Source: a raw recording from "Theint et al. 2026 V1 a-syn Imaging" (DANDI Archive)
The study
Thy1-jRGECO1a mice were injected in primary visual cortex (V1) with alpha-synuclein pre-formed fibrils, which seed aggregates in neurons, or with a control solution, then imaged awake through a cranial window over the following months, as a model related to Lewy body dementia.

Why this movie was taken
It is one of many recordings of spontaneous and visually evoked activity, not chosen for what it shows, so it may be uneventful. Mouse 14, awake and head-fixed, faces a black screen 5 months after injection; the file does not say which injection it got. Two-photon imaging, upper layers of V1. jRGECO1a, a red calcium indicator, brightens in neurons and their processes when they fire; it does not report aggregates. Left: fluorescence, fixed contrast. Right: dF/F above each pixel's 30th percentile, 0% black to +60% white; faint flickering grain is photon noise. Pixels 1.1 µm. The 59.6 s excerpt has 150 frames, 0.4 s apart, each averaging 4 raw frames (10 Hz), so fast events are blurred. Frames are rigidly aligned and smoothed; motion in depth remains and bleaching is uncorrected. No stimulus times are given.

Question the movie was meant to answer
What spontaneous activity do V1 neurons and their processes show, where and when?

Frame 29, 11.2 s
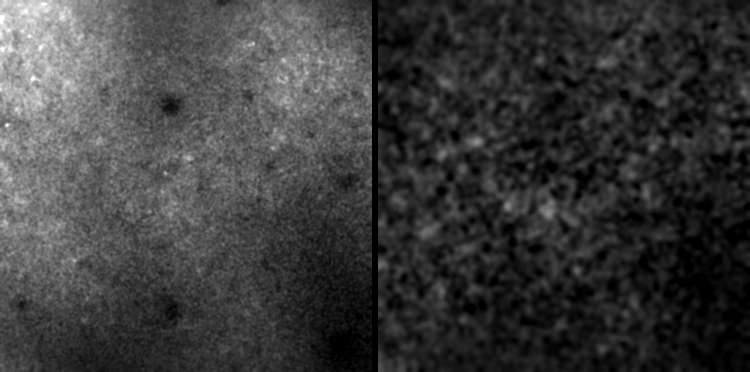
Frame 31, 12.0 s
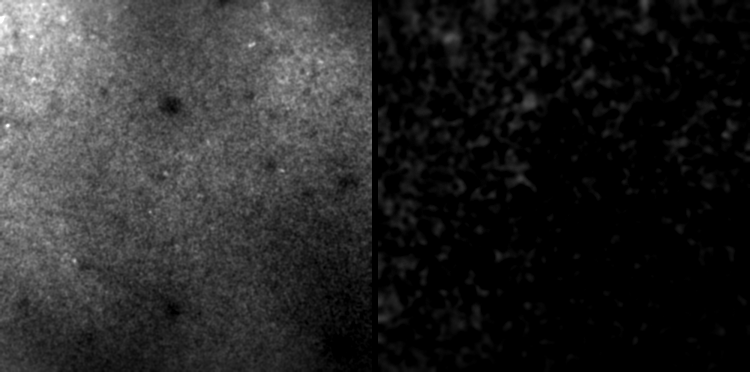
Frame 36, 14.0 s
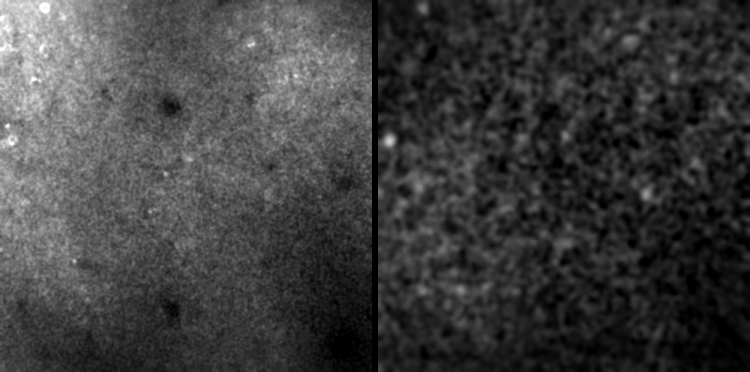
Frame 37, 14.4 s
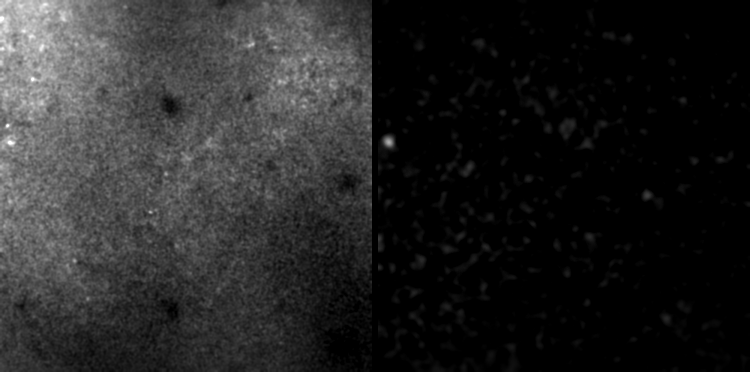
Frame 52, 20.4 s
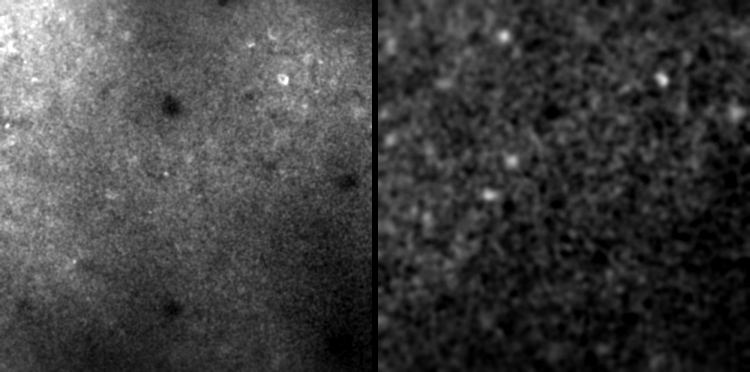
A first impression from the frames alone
A neighbouring pair fires only when the surrounding network is quiet, and may have a distant third partner. Seen: the same two positions, about 27 µm apart, brighten together at 8.4, 21.2 and 28.4 s. Each time the neuropil is near its floor or has just collapsed, and neither cell stands out at the large broad rises in the sampled frames. In the contact sheets a fainter spot toward the upper edge sits at the same place at 8.4 and 21.2 s, which the notes did not report. Known: cortical neurons differ in how tightly they follow population activity. Inference: the pair is coupled or shares private input that is expressed when shared drive withdraws, and may belong to a small group with the distant cell. The pair could also be one neuron's soma and dendrite, and broad neuropil light could hide the cells during rises.

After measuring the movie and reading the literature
One V1 neuron fires when its surroundings dim
In one minute of a mouse's visual-cortex activity in darkness, two neighbouring cells and a fainter third site brightened together three times while the surrounding tissue was dimmer than usual; in a second one-minute recording of the same field one of those cells again flashed at dim moments, but mostly without its partners.

The decisive tests, a z-stack, running and pupil records, and all 3,000 frames, cannot be run here, and the test for repeated joint firing came out against it.

Three times in this minute of darkness, two neurons just right of centre flash together. Cell A passes threshold at 8.4, 21.2 and 28.4 s, its neighbour B at exactly these three, and a weaker upper site C at two of them. C also fires alone. A rises 32-44% while its surround barely changes, with a calcium-like decay, so the flashes are real. A and B look like two cell bodies about 24 µm apart: two rings, with B rising earlier before the first event.

Is it quiet-time firing? The field's mean brightness ranks at 20, 28 and 4%, while events here usually sit near 66%. Three events are weak proof: p is 0.047, 0.13 after detrending, and 0.14-0.29 when events down to 2.5 sigma count, because one or two small ones occur in bright frames. Frame 54 is mid-level once drift is removed. The mean is also not pure neuropil, since vessel shadows follow it.

The grating movie shows the same field, so site and direction could be fixed beforehand. All 7 of A's events there fall in the dimmest quarter, at p 0.007, the smallest that test can give. Together that is 10 of 10 events above 3 sigma in 2 of 2 movies. Against it, the grating events are small, come in sharper frames, and only 4 of 7 survive focus correction. A focus check run after the first draft favours activity: 14 static spots of similar contrast stay flat (median 0.14, maximum 1.6 sigma, A 3.8). Outside events A shows no anticorrelation with brightness.

The group is not shown to be stable: in gratings B joins 1 of 7 events and C 1 of 7. No other close pair sharing three dim-time events was found in the six movies by a search that does find this one, although mouse 967 has 2 of 66 single sites that lean to dim frames.

I conclude that A probably couples negatively or little to its population, and that a small group fired with it in this minute. Coupling between the cells, shared private input and any link to alpha-synuclein are untested; the injection is unknown. Variable population coupling and small ensembles in V1 are known (nearest opened; also 32, 37), so this is a new case of a known kind. The source paper could not be read.

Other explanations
Chance coincidence of the three main events with dim frames (about 25% for the pair; lower for A). For: n = 3, detrended p 0.13, chosen from 32 sites with 3 or more events. Against: A repeats in gratings.
Focus change in depth (about 15% for grating events, under 5% for the three main events). For: sharpness-brightness correlation -0.55 in gratings, sharper frames at all 7 events, residual scatter larger in dim frames (1.41 against 0.85), 8 sites in the peri-event map against a null median of 2 and 95th percentile of 4. Against: similar static spots stay flat, 4 events survive, and no negative excursions beyond 2.5 sigma appear without focus covariates. An out-of-plane bright cell coming into view at A is not excluded.
Broad light hiding the cells (under 5% for A). Added events of A's median size are recovered at rank above 0.3 in 100% (main) and 83% (gratings; 78% at low rank). An earlier display-like measure at 60% amplitude gave 76% high against 95% low. B was not tested this way.
One cell's soma and dendrite (about 10%). Against: two rings; B rises at frames 20-21 before A peaks; A's grating events mostly lack B. Limit: B may be below detection there. Needs a z-stack. Lobe A2 at 11 px may be A itself or another cell (4.7, 2.1, -0.1).
Quiet network: other active sites were 1, 3, 1 against a mean of 3.8 and 1.7 in dim frames; at frame 54 it was not unusually quiet.

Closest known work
Nearest: PMC13171287 (opened at passages), macaque V1/V4, soloists to choristers, coupling similar in spontaneous and driven activity. Same: V1 cells that follow the population weakly, across conditions. Differs: spikes in monkey. Left as new: one mouse V1 cell whose events all fall in dim-field frames in two recordings, and one minute of joint firing with two other sites.
PMC7224697 (opened at passages): population coupling by calcium imaging in awake mouse V1, citing Okun et al. 2015; studies tuning plasticity.
PMC8376248 (opened at passages): V1 layer 2/3 ensembles in spontaneous and evoked activity, some transient; no tie to low neuropil in the passages read.
PMC11934222 (opened at passages): a minority of rat frontal pairs anticorrelated in nonREM sleep; other state and area.
PMC11015011 (opened at passages): V1 neurons inactivated during stimuli; not quiet-time firing.
PMC8643497 (opened at passages): striatal fibrils raise whisking-related correlation in S1, not stationary.
PMC5955878 (opened at passages): a smaller V1 pool activates or stays neutral while most fall in seizures.
Okun 2015 (tried as PMC4449271) and Stringer 2019 (tried as PMC6525101) could not be opened; they may be closer.

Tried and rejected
Display scaling: rejected, left-panel light rises 32-44%. Lateral motion: local shifts at most 0.3 px. Shared out-of-plane pattern: event-frame patterns outside the cells correlate 0.07-0.09 against dim-frame null 0.06 (90th) and 0.08 (95th percentile); slightly high, not decisive. Grating phase: no fixed phase, weak period, no onset times, so stimulus dependence is untestable. Field mean as pure neuropil: not accepted, vessel areas follow it at 0.64-0.77 of its fractional size, so it includes out-of-focus light or gain. First close-pair search missed A-B; replaced by one that finds it.
Processing: each frame averages 4 raw frames, so order within 0.4 s is unresolved and joint firing may hide a lag. A dF/F panel could mask cells on bright backgrounds, so all tests used the left panel. The excerpt is 600 of 3,000 raw frames, so 'only' and the 3-event count apply to this minute. Single-plane imaging and not a projection, so depth mixing is limited but not excluded. Averaging or excerpting cannot make the three joint events, but could make three dim-time coincidences look like a rule.

